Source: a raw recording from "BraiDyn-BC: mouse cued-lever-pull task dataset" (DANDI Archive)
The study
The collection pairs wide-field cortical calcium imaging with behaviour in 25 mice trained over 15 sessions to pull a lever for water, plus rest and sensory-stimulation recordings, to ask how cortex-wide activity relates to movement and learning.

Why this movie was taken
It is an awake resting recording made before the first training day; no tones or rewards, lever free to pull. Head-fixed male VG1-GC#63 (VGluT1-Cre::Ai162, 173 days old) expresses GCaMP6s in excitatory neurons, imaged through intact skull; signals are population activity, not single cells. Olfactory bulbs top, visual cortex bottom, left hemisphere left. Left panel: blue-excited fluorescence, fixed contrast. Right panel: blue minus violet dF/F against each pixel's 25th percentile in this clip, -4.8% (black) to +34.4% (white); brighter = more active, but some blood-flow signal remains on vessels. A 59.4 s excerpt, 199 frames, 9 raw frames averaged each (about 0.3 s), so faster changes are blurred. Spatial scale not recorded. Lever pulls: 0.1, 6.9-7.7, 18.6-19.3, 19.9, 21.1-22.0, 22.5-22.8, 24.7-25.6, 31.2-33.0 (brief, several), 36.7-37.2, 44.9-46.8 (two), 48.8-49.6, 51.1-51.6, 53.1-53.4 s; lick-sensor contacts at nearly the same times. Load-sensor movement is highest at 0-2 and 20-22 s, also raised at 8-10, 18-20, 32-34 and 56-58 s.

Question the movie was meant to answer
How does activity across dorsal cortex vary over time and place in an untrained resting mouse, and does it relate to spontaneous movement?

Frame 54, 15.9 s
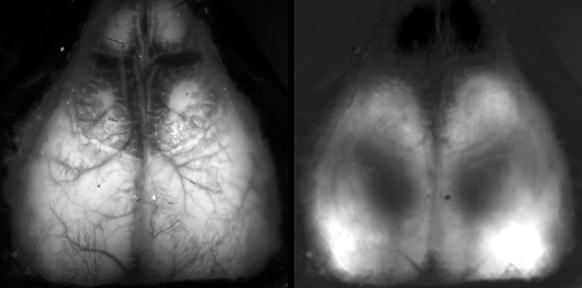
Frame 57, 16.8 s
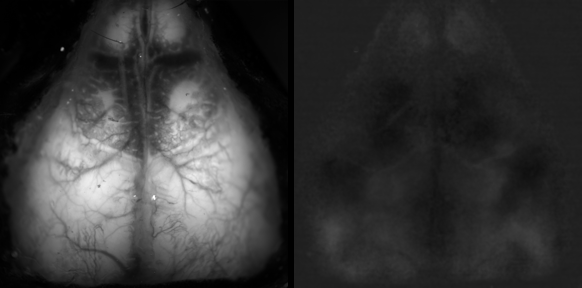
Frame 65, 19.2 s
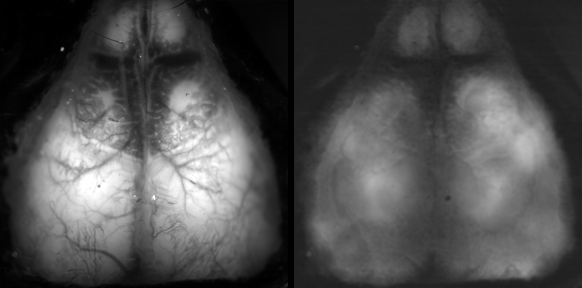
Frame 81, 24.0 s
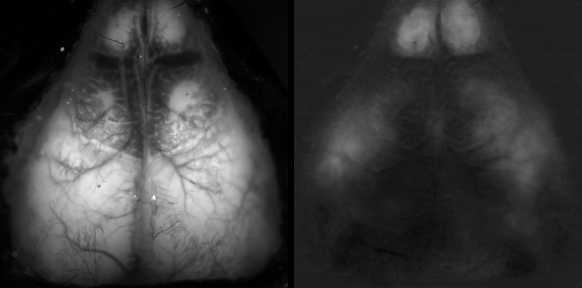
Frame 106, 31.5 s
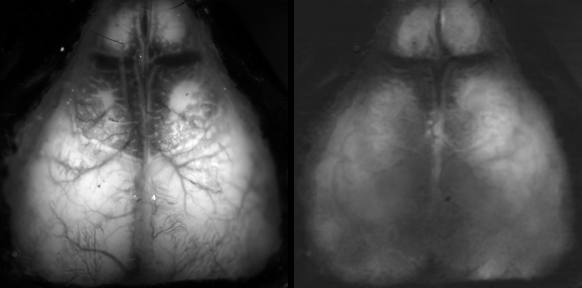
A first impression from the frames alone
Visual-centred bursts recur at a nearly regular interval of about 7 s. Frames: bursts start at 15.9, 22.8, 30.0, 36.3, 44.1 and 51.0 s, giving intervals of 6.9, 7.2, 6.3, 7.8 and 6.9 s. They reach near-saturating dF/F within one or two 0.3 s frames on both sides and spare medial somatosensory-parietal cortex. The spacing is tighter than a random process would usually give, while the pulls and movements around the bursts vary. Inference: a slow arousal or brainstem rhythm, regular eye movements, repeated abnormal synchrony in a GCaMP6 line, or an unnoticed periodic light or sound in the rig could set it. Six events cannot establish a rhythm.

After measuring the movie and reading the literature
Evenly spaced visual-cortex flashes, but no lasting rhythm
In one minute of rest, one mouse showed six sudden flashes of activity in both visual cortices about 7 s apart, each with a tiny shift of the brain image, but none of five other recordings had that spacing, so a 7-second clock is not established.

What could not be tested comes first: eye and body video, full-rate data, the other nine minutes of this session and LFP were unavailable, so cause and any lasting rhythm stay open.

At rest this mouse's cortex alternates between quiet and broad movement-related activation. Six briefer events stand out: visual cortex on both sides jumps 16-30% dF/F within one or two 0.3 s frames, while medial parietal cortex changes far less. The map is stereotyped. The jump is in uncorrected blue fluorescence and not off the brain, so subtraction and display scaling did not create it. Averaging to 0.3 s limits timing and width but cannot make 7 s intervals regular; choosing one minute of ten, and a strict event definition, can.

The five intervals have a coefficient of variation of 0.08, unlikely for random times (p <= 0.0006; 0.001-0.005 against moderately regular trains), but chosen after the fact. Predicted bursts near 1.9, 8.9 and 58 s are missing, and looser thresholds make the train irregular. The spacing appears in 0 of 5 other movies. The event type does recur in 3 of 5: ten in the same mouse on day 7, one on day 9, two in another resting mouse, 2.1-12.3 s or 31.8 s apart. Two resting mice show none. Two comparison movies are task sessions, so a rhythm special to this rest session is not excluded.

The first reader did not mention a mechanical correlate. Sixteen of 19 bursts in four movies coincide with brain-image displacement above that movie's 95th percentile (p 0.005-0.015 per movie). Rim and frontal pixels agree, and brightness alone would give at most 0.02 px. The displacement is two to five times that at pulls without bursts. So something abrupt, beyond an ordinary pull, accompanies the bursts. The converse fails: 36 of 55 displacement peaks have no burst. Locking to pulls is significant only on day 7 (9 of 10, p = 0.013), not in this movie.

I infer a twitch, startle, blink or saccade (about 50%); V1 responses to saccades survive retinal block (PMC9534749). The chief rival is abnormal synchrony with a jerk (about 25%), as in GCaMP6 lines (PMC5604087). Size, symmetry and jerk fit; the visual focus does not, widths are mixed, and the authors report none in these animals (Fig. S2 not seen).

So the bursts are real and tied to small brain movement in the two mice that show them. A 7 s pacemaker is not demonstrated. Passages read in the paper do not describe the bursts or their timing.

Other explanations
1. Abnormal hypersynchronous (interictal-like) discharge with a myoclonic-type jerk (about 25%). For: bilateral, brief, stereotyped, about 0.1/s, GCaMP6 line, jerk larger than for pulls. Against: published events are most frequent antero-laterally and usually weak in visual cortex; the authors report none; only 3-4 of the six main bursts are narrower than 1 s in V1 and none in day 9 by the width test; 0.3 s averaging hides true width; no LFP.
2. Genuine slow intrinsic rhythm of about 7 s (about 10%). For: CV 0.08 in five intervals. Against: missing at both ends of the clip, definition-dependent, 0 of 5 other movies.
3. Sound or light in the rig (about 10%); it could also cause a startle jerk. For: bilateral, abrupt, visual-centred. Against: darkness, sound-attenuating box, light shield; irregular or absent elsewhere. Rig logs not available.
4. Motion or haemodynamic artefact (<5%). Displacement <=0.17 px in main cannot lift broad areas 16-30%, and raw blue rises too; thin lines at vessels are motion relief.
5. Ripple-linked activation (<5%): retrosplenial focus expected (PMC7096182, abstract); here V1 leads in size. Not tested.

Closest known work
Nearest: PMC5604087 (opened), interictal-like events in GCaMP6 lines. Same: brief, >10% dF/F, bilaterally symmetric, >0.1 Hz. Differs: usually antero-lateral, often weak in visual cortex, mainly Emx1-Cre;Ai93; Ai162 not in its tables. Left as new: a visual-centred form in two VGluT1-Cre::Ai162 mice with a sub-pixel brain jerk, of unknown cause.
PMC5550430 (opened, passages): picrotoxin interictal events in awake mouse V1, median 0.5 s, 13.4/min; differs: drug-induced focus.
PMC9534749 (opened, passages): saccades drive V1 after retinal block, head-fixed rate 3.1/min; differs: single neurons, no cortex-wide burst or 7 s spacing.
PMC9876570 (opened, passages) and PMC7096182 (abstract only): cortex around hippocampal ripples; differ in focus and signal.
PMC6510533 (abstract only): bilateral spontaneous fluctuations.
PMC13738511 (only a stub opened): nothing usable.

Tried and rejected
Duplicate frames or clipping: none, <=2.2%. Field-wide flash: off-brain 0.1-1.2% in main, up to 2.0% in day 7 against 28-35% in V1. Displacement as leakage from brightness: rejected by simulation, rim pixels and frontal pixels. Displacement explained by ordinary pulls: rejected, pulls without bursts move less. First displacement test compared 3-frame maxima with single-frame percentiles; replaced by the matched test in a check. Constant 7 s period across movies: rejected. Pull locking in main: not significant. Not possible: whole session, violet channel, 30 Hz, video, LFP. Literature search ended before a quasi-periodic-pattern query.

